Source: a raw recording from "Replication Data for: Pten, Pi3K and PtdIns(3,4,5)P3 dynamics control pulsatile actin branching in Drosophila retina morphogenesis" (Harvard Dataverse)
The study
The authors film living Drosophila retinas (pupal, inferred; exact age not recorded) by confocal microscopy and compare wild-type eyes with eyes altered in Pten, Pi3K or Rac, using reporters of junctions, F-actin, myosin II, PIP3 and other proteins. Pi3K makes the membrane lipid PIP3; Pten removes it.

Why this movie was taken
It is one of several recordings of F-actin in pten3 mutant eyes (EGUF method), collected for comparison with wild type and other mutants. Grey is Utrophin::GFP, which reports F-actin. The view is face-on to the ommatidia; in general each has four cone cells inside two primary pigment cells, surrounded by lattice cells and bristles, but nothing is labelled in the frames. There are 60 frames; the interval is not recorded, inferred to be 1 min (about an hour in all). Recorded pixel size 0.110 µm, before any downscaling for display; no scale bar or clock. No stimulus is recorded. Each frame is a smoothed, drift-corrected z projection: depth is lost and black margins are padding. The eye is curved and the slab thin, so dark edges, changes in visible area or fading may be focus drift or bleaching. Brightness cannot be compared between movies.

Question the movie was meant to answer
How is F-actin distributed in cells of a retina mutant for pten, and does it change over time?

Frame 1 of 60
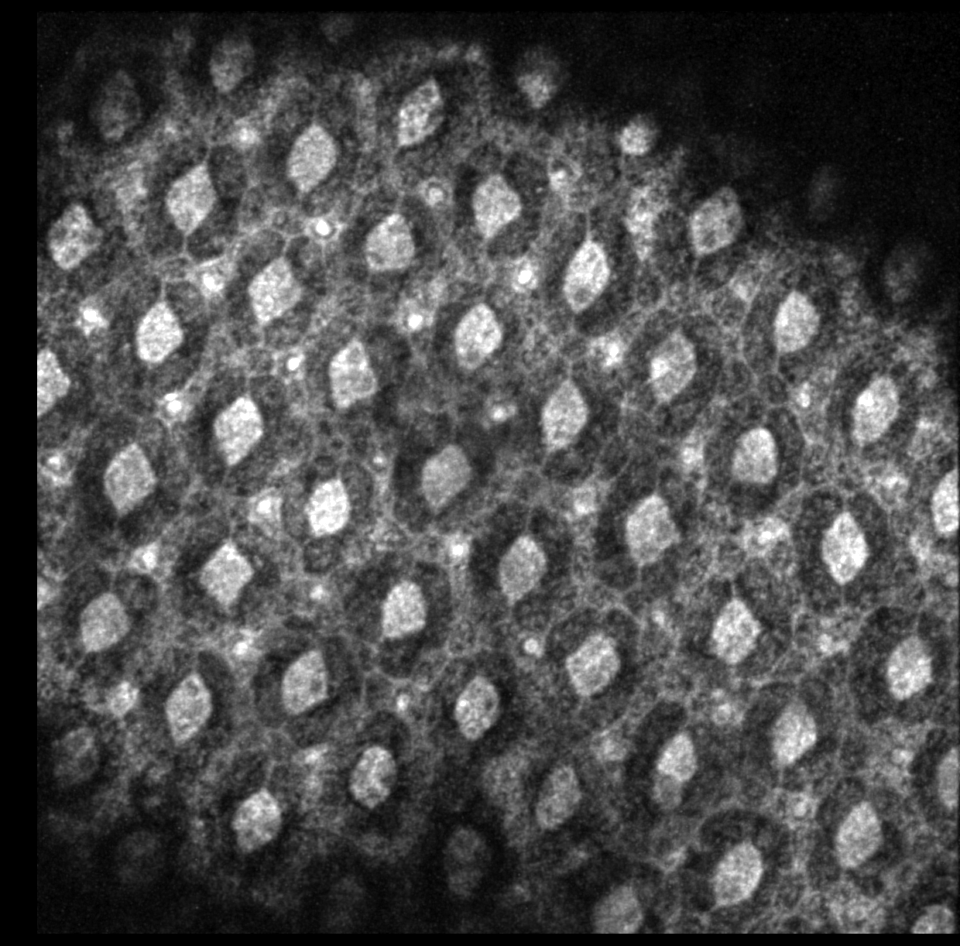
This pupal retina is an epithelium of repeating ommatidia, each a lens-secreting quartet of cone cells enclosed by two primary pigment cells and framed by shared lattice cells and mechanosensory bristles. From other work, such cells hold their shape by balancing adhesion and myosin II tension at junctions against protrusive, branched actin. PIP3 can promote the latter through Rac, so losing Pten, which removes PIP3, should tip the balance if this pathway limits actin here. Utrophin::GFP lets us ask where F-actin sits and whether it turns over.

At the start, F-actin differs sharply by cell type. The cone cell quartets carry dense apical F-actin, filling compact, often diamond-shaped clusters, while the primary pigment cells around them are poor in it. Thin strands run from the poles of many clusters to the outer rim, probably the junctions where the two primaries meet. Lattice cells hold an intermediate, patchy meshwork that partly hides their borders, suggesting medial as well as junctional actin. Small intense spots, some ring-like, recur between ommatidia and are probably bristle cells.

The array is recognisable, though cluster shapes vary. One still frame cannot show turnover or attribute any feature to Pten loss; dimming toward the edges probably reflects the eye's curvature.

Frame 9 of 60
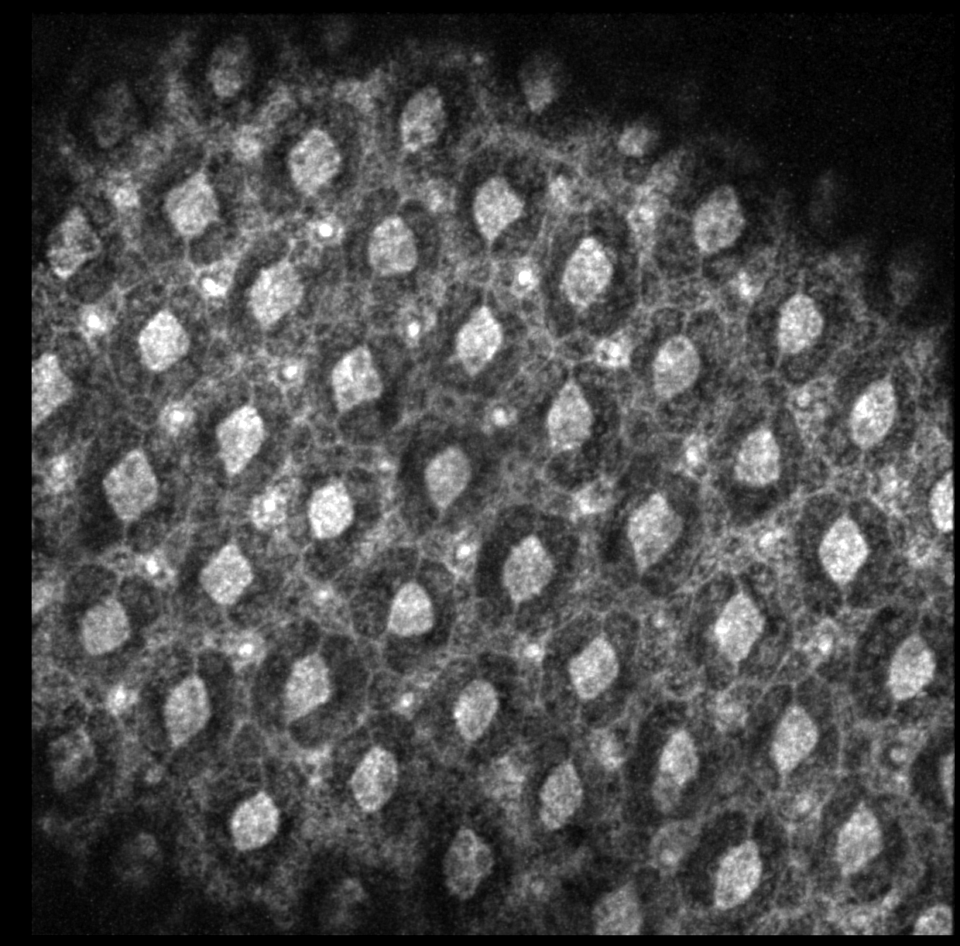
The retina keeps its architecture while its actin shifts locally. Each cone cell quartet stays within its own pair of primary pigment cells, the bristle-like foci persist between ommatidia, and I see no clear neighbour exchange. Within that fixed array, the quartets change outline modestly and not in step: one near the dim upper margin becomes broader and develops dark gaps in its apical actin, while a neighbour loses its sharp poles and becomes squatter. Patches of lattice-cell F-actin also shift, alternately veiling and revealing cell borders.

This pattern fits apical actin being assembled and dismantled within minutes, with protrusion and contraction probably pushing and pulling on shared contacts; in other work on this retina, medial actomyosin in lattice cells pulses and their contacts alternately contract and grow [PMC12848579]. The gaps near the margin are weaker evidence. The upper margin fades steadily and then, between frames 8 and 9, both the upper and lower margins brighten by about a quarter to a third in one step while the centre does not change, so the sampled depth was probably reset and margin caps partly follow it. There is no tissue-wide biological trend yet, and nothing here isolates an effect of Pten loss.

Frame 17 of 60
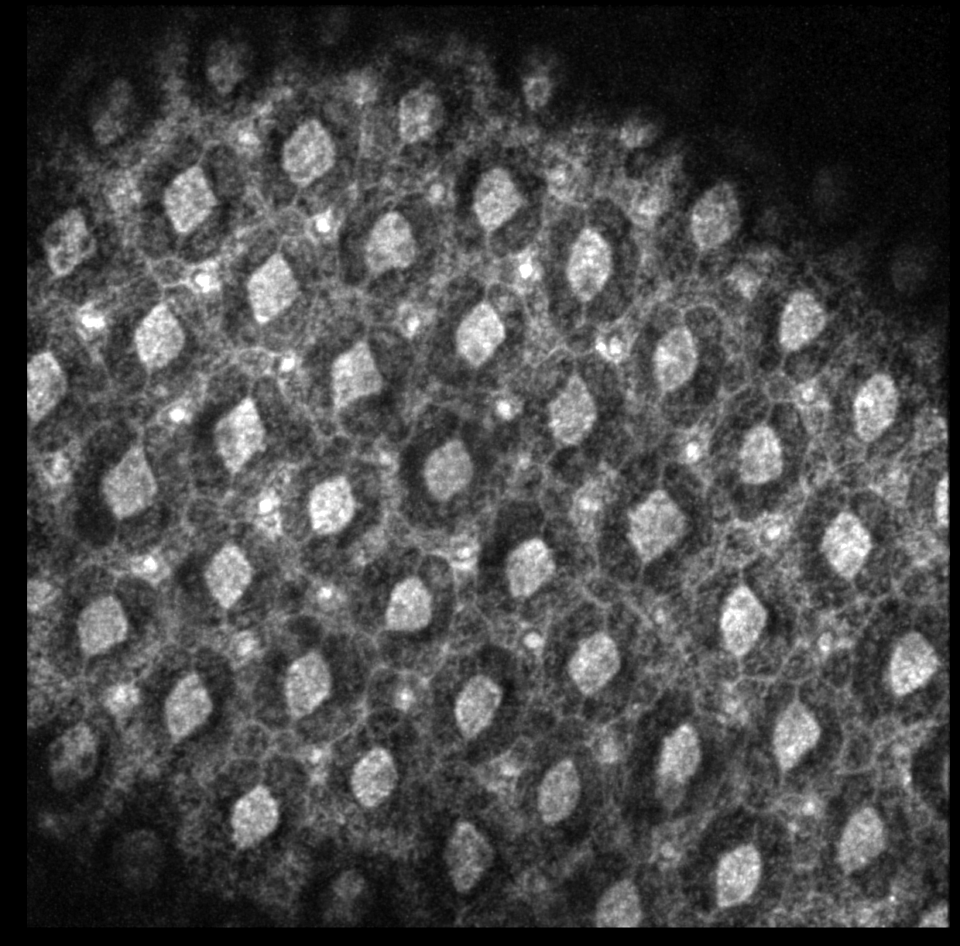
The cone cell quartets keep reshaping without net growth or shrinkage shared across the tissue, as expected if each ommatidium balances its own forces. In the better-focused half of the eye, one quartet goes from a tall kite to a broad, angular diamond, wavering on the way, while the quartet diagonally next to it narrows into a lens. Their dense apical F-actin persists through these changes, so the cap is probably remodelled in place, with pull from the cone cells and the surrounding primary pigment cells shifting its corners.

Between ommatidia, lattice-cell outlines and the rims of the primary cells now stand out more in several places, with less medial meshwork over them. This veiling comes and goes within a few frames, which fits rapid medial actin turnover, but slight focus shifts could contribute. Cells keep their neighbours as far as I can follow them. Without wild type, none of this can be assigned to Pten loss.

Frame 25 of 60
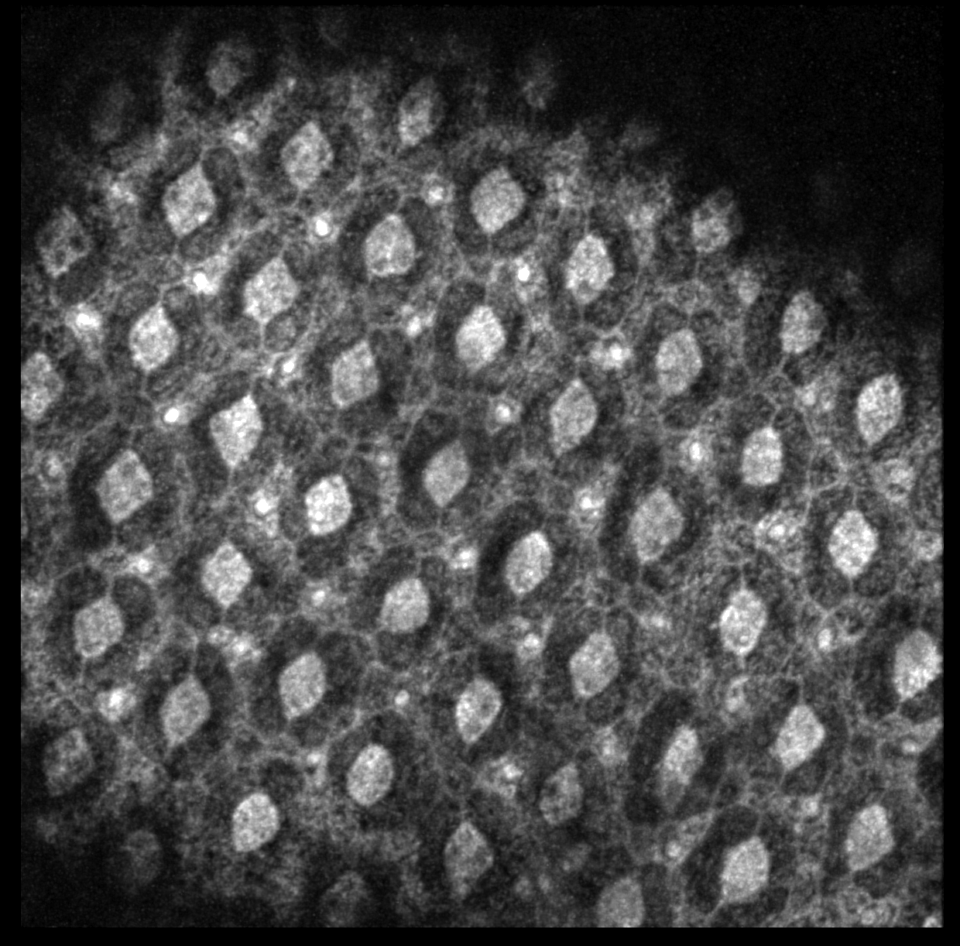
The ommatidia keep remodelling their apical actin one by one. A broad, angular cone cell quartet in the right half of the eye becomes taller and narrower, wavering as it does so, while one nearer the upper margin shortens from a long lens to a compact kite. Such opposite changes argue against a uniform tissue stretch; forces at the quartets' contacts with their primary pigment cells probably shift locally.

Toward the right margin, lattice-cell borders sharpen and seem to converge on a small star-like point over the later frames. Medial actin may have thinned there, junctional actin may have risen, or contacts may have shortened; I cannot confirm a neighbour exchange.

Several quartets near the eye's edges dim and show dark gaps, more likely from a change in sampled depth on the curved surface than from actin loss, since central quartets keep dense caps. The cell array itself holds.

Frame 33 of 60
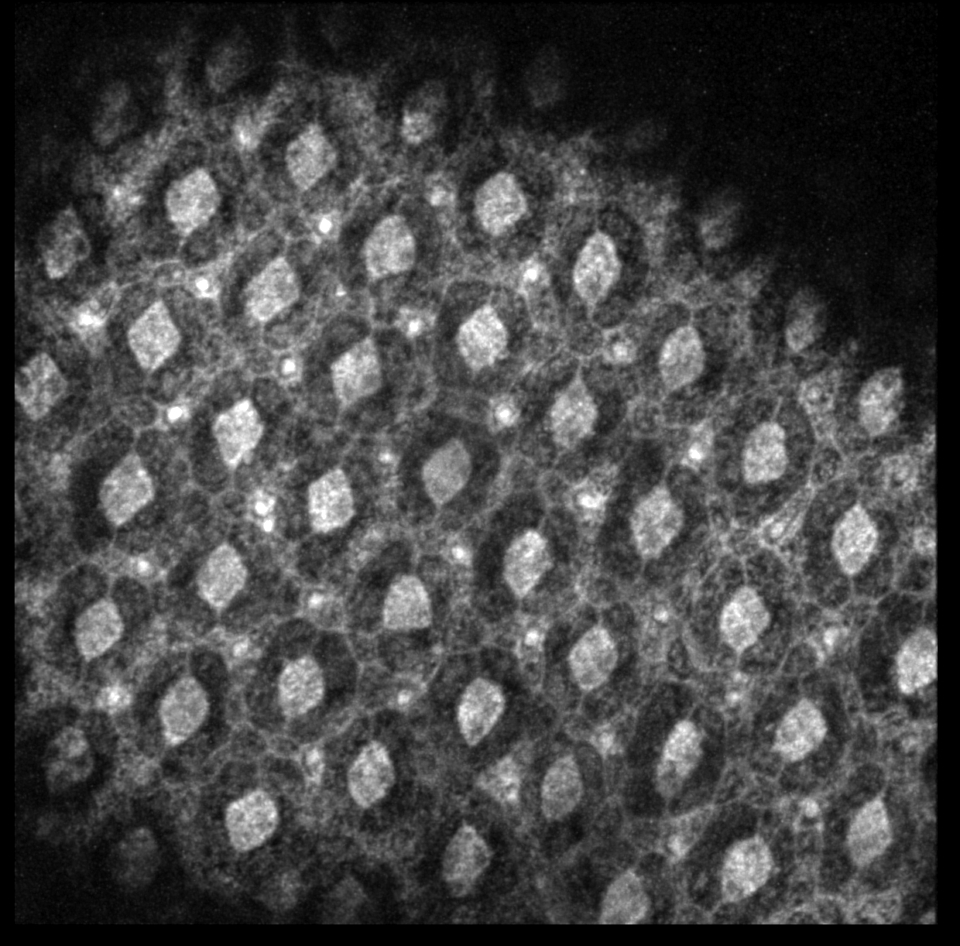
Lattice-cell contacts shorten and lengthen again without changing partners. The star-like point near the right margin opens during this interval: by frames 30 to 33 the lattice cell squeezed between the tips of two ommatidia has a rounded face with clear borders. This looks like a contact that contracted and then re-expanded, as pulsing lattice-cell actomyosin does in other work [PMC12848579], rather than a completed neighbour exchange. Myosin is not imaged here, so the force is a guess, and a slight depth change could sharpen the borders.

The bristle-like focus next to it persists in every frame. A second small spot flickers beside it, and toward frame 33 bright strands run from the focus to the next lattice corner, probably actin along the borders of the lattice cell there.

The quartets keep reshaping one by one. The central one broadens slightly, but its cap is no dimmer relative to its neighbours than at the start: it holds about three quarters of their Utrophin::GFP signal, so this is a lasting difference between ommatidia, whether from less cap actin, less reporter or a deeper apex. A quartet below it flattens along one side into a dome, most clearly in the last few frames, suggesting a changed force balance with its primary pigment cells. Fading along the upper-right edge still fits depth drift.

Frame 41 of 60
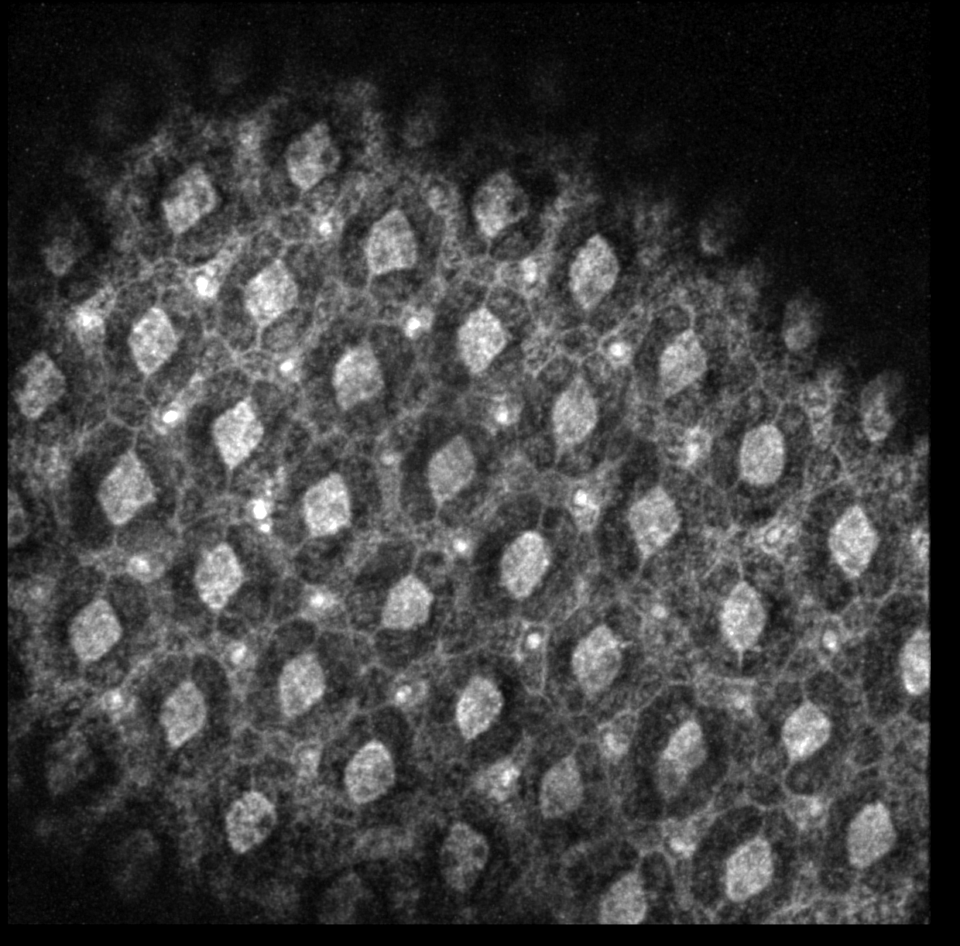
Individual ommatidia keep adjusting their apical shape, and some earlier distortions now relax. The dome-shaped cone cell quartet below the dimmer central one regains corners and becomes a tilted diamond, while a quartet toward the right margin loses its points and rounds into an oval only at the end. Such reversible, unsynchronised changes fit shifting force balances between cone cells and their primary pigment cells; in wild-type eyes the contacts between these two cell types carry about twice as much myosin II as those between cone cells [PMC5443664]. The central quartet stays dimmer than its neighbours, so its weaker actin cap is not a brief flicker.

The bristle-like focus near the right margin persists. The strands linking it to the next lattice corner fade and sharpen from frame to frame, still showing as a pair near frame 38 and as a single clear border near frame 40. Lattice-border actin is therefore probably fluctuating there, although small depth changes would look similar.

In the upper half, lattice-cell outlines sharpen as the medial meshwork thins. The upper margin loses about a third of its signal at the same time and its quartets develop dark gaps, so a shift in sampled depth probably contributes alongside actin turnover. I see no clear neighbour exchange.

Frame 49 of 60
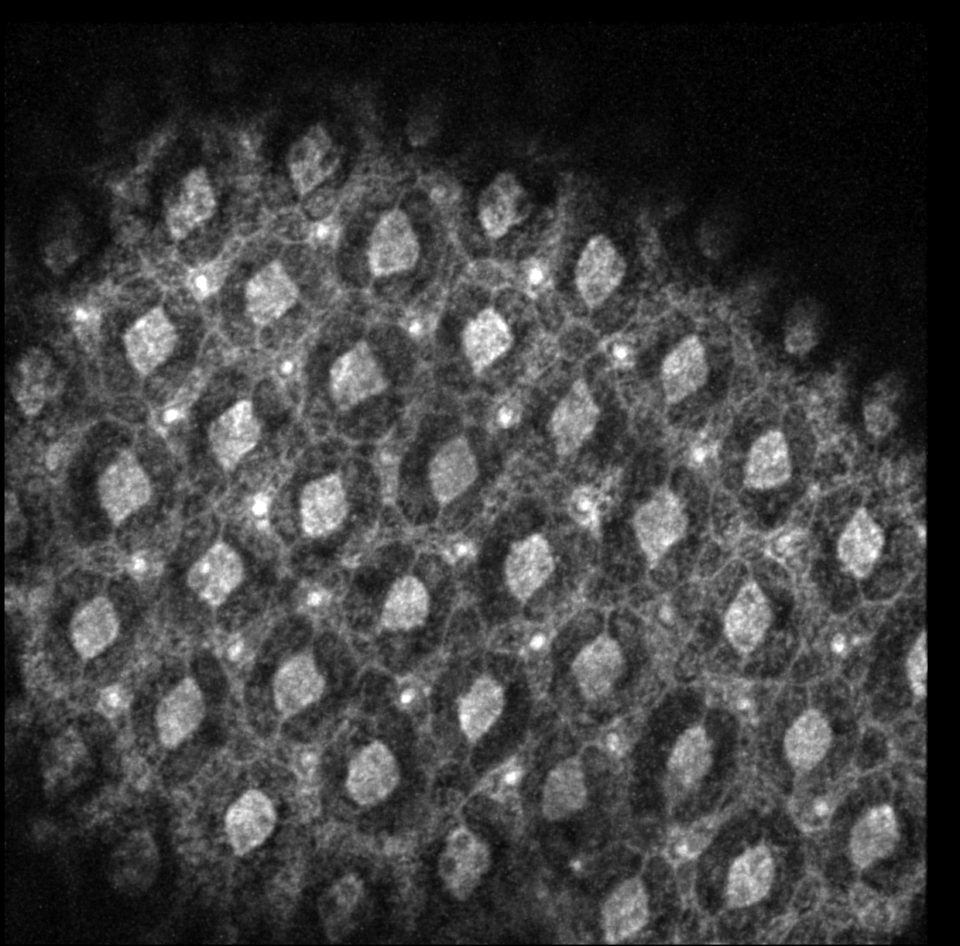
The cone cell quartets keep remodelling reversibly, each on its own course. The quartet toward the right margin that had rounded into an oval regains corners and a flatter base, so that rounding was a passing state. Another, lower on the same side, does the opposite, going from an angular kite to a smooth oval by the end. Probably the pull on each quartet's corners, where cone and primary pigment cells meet, rises and falls locally. The central quartet stays dimmer than its neighbours.

The bristle-like focus near the right margin stays bright throughout. The lattice-cell borders leading from it soften around frames 46 to 48 and one becomes clear again by frame 49. This fits fluctuating border actin, without showing separate pulses or a rhythm.

Both the upper and lower margins brighten by about a fifth to a quarter in a single step between frames 42 and 43 while the centre stays level, as they did between frames 8 and 9. The filling of a gapped cap at the lower edge is therefore probably a reset of sampled depth, not actin assembly; the upper margin then fades again as drift resumes. Ommatidial neighbours appear unchanged.

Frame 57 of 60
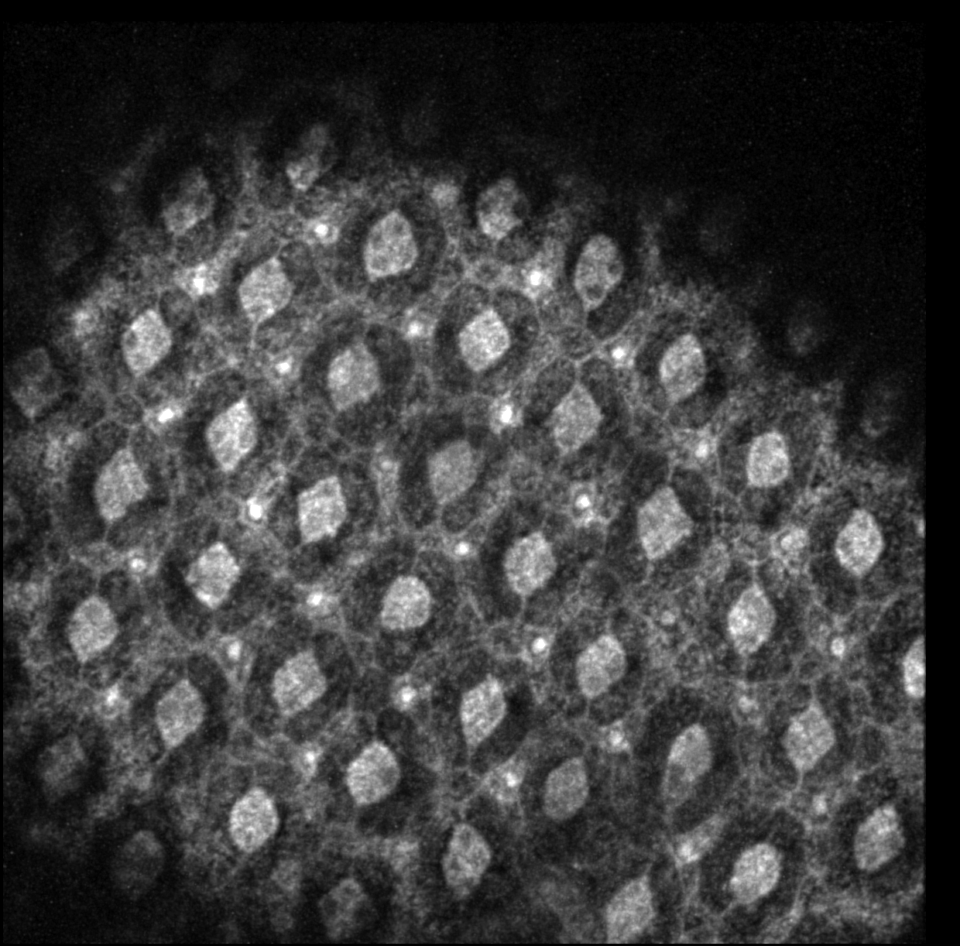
The cone cell quartets continue their independent, reversible remodelling. One next to the persistently dim central quartet starts with a corner jutting to one side, then rounds up, and over the last few frames its cap slips from slightly brighter to about 8% dimmer than the neighbouring caps. It dipped by a similar amount around frame 24 and recovered, so this looks like ordinary fluctuation, from actin turnover or small depth changes, and not like the central quartet's lasting deficit.

Toward the lower right, the quartet that had smoothed into an oval regains corners and a thin strand at its pole, so that rounding was also temporary. A nearby quartet keeps a rounded dim lobe at one end. The lobe has been there since the first frame and is about the size one cone cell would occupy, so one of its four cells probably has less apical actin or a deeper apex.

The bristle-like focus near the right margin persists, with lattice borders still visible around it at frames 50 to 53. Upper-edge quartets lose signal together, which fits drift in sampled depth. The array holds, with no clear neighbour exchange; what Pten loss contributes still needs wild-type comparison.

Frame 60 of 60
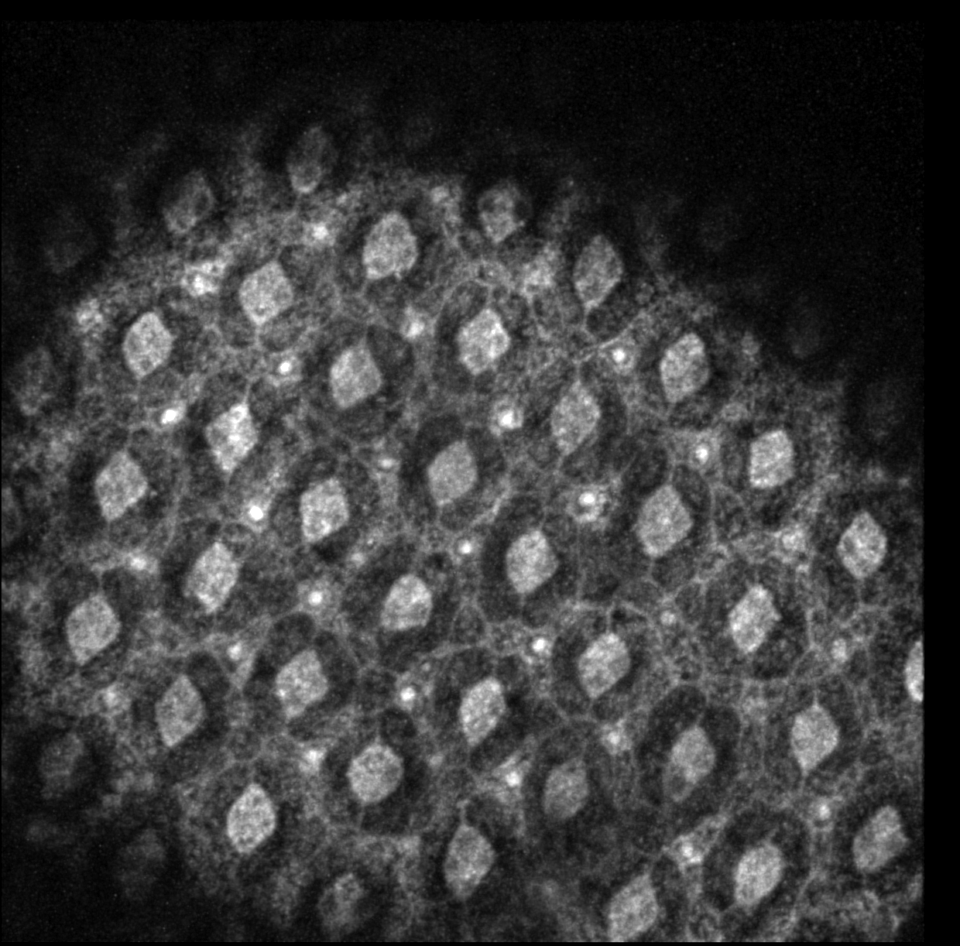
F-actin at cell borders keeps fluctuating locally to the end. In the lower right, two or three ommatidia show thinner, more continuous primary cell rims and clearer lattice borders in the last two frames as the haze over them thins. Others do not sharpen, and the contrast of borders across that part of the eye stays flat, so this is local actin change or a slight local depth change, not a switch of the tissue. The quartet with the dim lobe ends shorter, but the lobe is still there, so its shape has changed while the unevenness remains. The rounded quartet beside the central one regains most of its cap signal. The central quartet's cap is still weaker than its neighbours', although the gap has narrowed from about a quarter to roughly a fifth or less as its neighbours faded more than it did.

Over the whole recording, F-actin stays dense in cone cell caps, sparse in primary pigment cells and patchy in lattice cells. Quartet outlines and lattice borders remodel locally, reversibly and out of step, while the cell arrangement holds as far as I can follow it. So actin is dynamic in this pten mutant retina, but whether Pten loss alters its amount or turnover needs wild type imaged alike.

